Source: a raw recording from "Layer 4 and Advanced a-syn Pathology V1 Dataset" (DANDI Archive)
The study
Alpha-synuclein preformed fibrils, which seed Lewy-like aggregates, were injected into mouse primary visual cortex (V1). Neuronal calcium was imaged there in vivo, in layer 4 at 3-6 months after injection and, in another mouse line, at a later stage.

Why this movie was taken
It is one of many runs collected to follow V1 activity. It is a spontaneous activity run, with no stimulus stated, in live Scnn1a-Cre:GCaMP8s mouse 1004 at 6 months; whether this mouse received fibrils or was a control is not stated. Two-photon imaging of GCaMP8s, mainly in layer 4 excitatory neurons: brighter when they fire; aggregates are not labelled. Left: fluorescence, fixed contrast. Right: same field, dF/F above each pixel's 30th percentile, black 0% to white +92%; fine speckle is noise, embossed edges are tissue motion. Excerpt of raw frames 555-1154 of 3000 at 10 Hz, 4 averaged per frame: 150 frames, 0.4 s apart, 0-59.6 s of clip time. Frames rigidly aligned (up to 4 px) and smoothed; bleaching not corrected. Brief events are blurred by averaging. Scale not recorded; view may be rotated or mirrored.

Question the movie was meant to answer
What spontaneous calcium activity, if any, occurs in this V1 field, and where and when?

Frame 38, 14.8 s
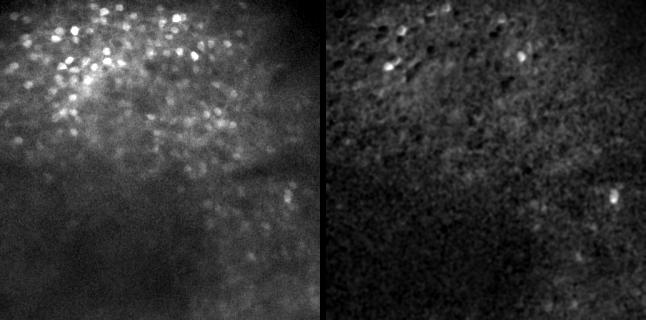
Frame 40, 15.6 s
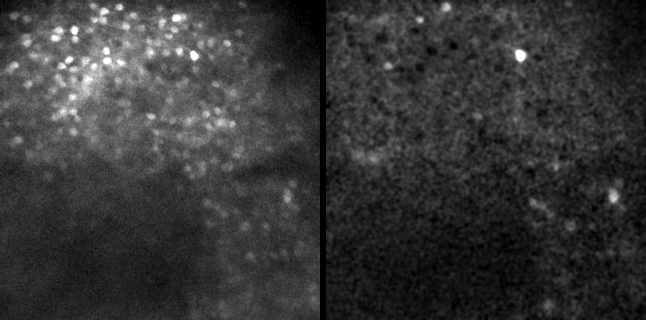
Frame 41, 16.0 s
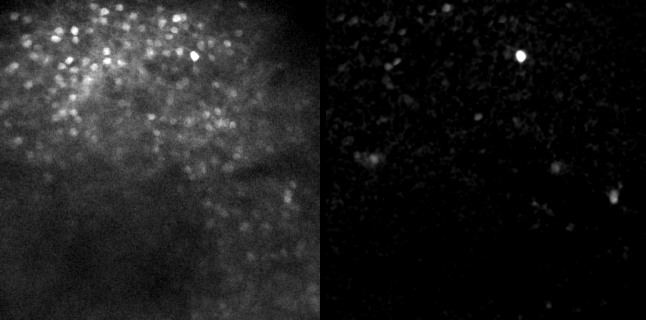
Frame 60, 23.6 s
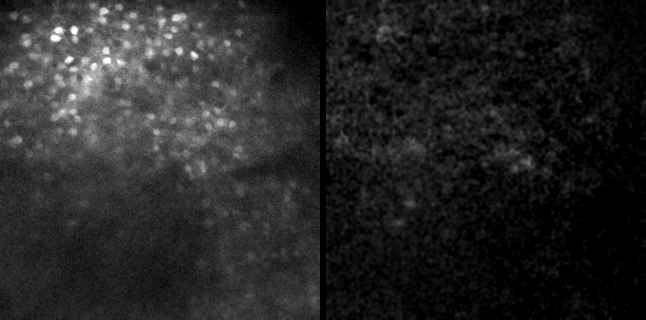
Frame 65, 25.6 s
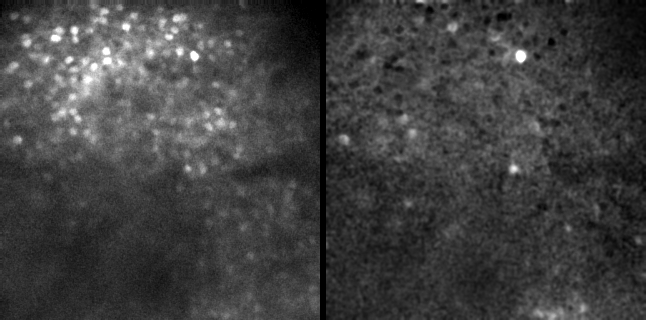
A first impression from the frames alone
A second recurring co-activity pattern beyond the streak, about 25 s apart. Seen: at 15.2-16.0 s the elongated source, an oblique chain of two or three touching spots and a source beside the streak are up together. At 40.4-42.8 s the same three places are up together again, while the inner-end group is not dominant. The oblique chain keeps its shape, so it could be adjoining cells or a soma with a dendrite. Inference: this side of the field may hold at least two partly separate assemblies. Signals other than the elongated source are weak, and two repeats cannot exclude coincidence.

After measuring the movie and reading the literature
Same few V1 neurons lit up together twice
In one minute of spontaneous activity in mouse visual cortex, three nearby places brightened together twice, about 26 seconds apart; the signals are real, but whether these cells form a special group depends on how the traces are corrected and remains unsettled.

Whether these cells form a special group is not settled: the test needed, the full 3000-frame run, was not available, and the tests possible on one minute disagree.

What is seen is clear. Over the minute, scattered groups in this V1 field take turns being active for a few seconds. At 15.2-16.4 s and again at 40.4-42.8 s, all five measured traces (both halves of the elongated source, both ends of the oblique chain, and the spot beside the streak) rose by 17-51% while the inner-end cell stayed at baseline. With brightness, haze, sharpness and shifts regressed out, these were the only two stretches when all three places were up. Averaging four frames could hide onset differences below 0.4 s but cannot make rises this long; taking 20% of the run does limit the count to two.

The details are looser than first described. The two chain ends have events of their own, so they are probably two cells. Members rose over about 3 s in the first episode. The second involved 55 of 291 sources against 17, sharing 7 where 3.2 are expected. The upper half of the elongated source returned near 50 s without the chain.

Evidence for a group: unsupervised clustering put the named sources together, and in held-out halves three of the four named seeds ranked above the median in all six variants. Evidence against: the chain's upper-left end ranked below the median in all six; a separate run put the elongated source at percentile 53; whole-field patterns in the two episodes were not unusually alike. A search over all local triples was not above chance with a shift null (p = 0.98) or in four of six label-permutation variants, but was in one (p = 0.002) and borderline in another (p = 0.09), both with the fullest regression. Repeatable pair correlations occur in all five other movies, so repetition itself is ordinary here.

Focus movement is not a good sole explanation, though tissue between cells did change between the second episode and the inner group's epoch, so it may add to their opposition.

The nearest known work is recurring spontaneous ensembles in layer 2/3 of mouse visual cortex (PMC8376248). Altered pair correlations are known in another fibril model and area (PMC8643497). This mouse's injection is not stated, so no link to alpha-synuclein can be drawn. Mechanism, cell identity and shared input are untested.

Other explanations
1. A distinct recurring assembly, core E, C2 and B with C1 loosely attached (about 24%). For: held-out ranks of 3 of 4 seeds, the p = 0.002 triple variant, shared sources in the lower right, p = 0.003, and the circular-shift p = 0.0002 for the named places, inflated because they were chosen for coinciding; E has 3 partners above 0.5 in both halves, null 95% is 1, though the average seed has 3.6. Against: the four or five other triple variants, C1, percentile 53, and only one main event per half.
2. Axial motion (about 9%). For: static pixels between sources anticorrelate between episode 2 and the inner epoch (-0.15 to -0.33; 5th percentile -0.26), so focus or neuropil may add to the opposition; one of four static comparisons between episodes (0.15) exceeds the 95th percentile of 0.12. Against: the other three are 0.01-0.06; sharpness r -0.14 to 0.22; members start at different times. No depth signal exists to exclude it.
3. Haze or global brightening (about 3%): r 0.02-0.21 with haze or global signal; survives regression.
4. Chain as one soma plus dendrite (about 1%): each end has its own events.
5. Fibril effect: untestable; injection status not stated, aggregates unlabelled.

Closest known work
Nearest: PMC8376248 (opened by passages): co-active ensembles recur in awake mouse visual cortex during spontaneous activity, tested against shuffles. Same: recurring spontaneous co-activity, two-photon imaging. Different: layer 2/3, 5-min sessions repeated over weeks. What is left as new: at most one example of two joint events in a mainly layer 4 field.
PMC8643497 (opened by passages): striatal PFF seeding raises spontaneous activity and whisking-associated pair correlation in layer 2/3 somatosensory cortex, with no correlation difference at rest. Different: area, layer, injection site; no recurring sets in the passages read.
PMC4338011 (not opened, abstract opening): spontaneous V1 ensemble patterns awake and under isoflurane; correlations increase under anaesthesia. Different: concerns brain state.

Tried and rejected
- Corner haze, global brightness and sharpness as the cause: effect survives regression.
- Focus shift as sole cause: weakly supported by static pixels, not fully excluded.
- Chain as a single object: rejected from solo events.
- Shift test on the named places (p = 0.0002): not accepted alone because the places were picked after seeing the coincidence.
- My own earlier statement that the group is no better than chance: withdrawn. It rested on one triple null and one seed ranking; a check shows both depend on nuisance regression.
- Following the same cells in this mouse's other runs: fields appear not to match.

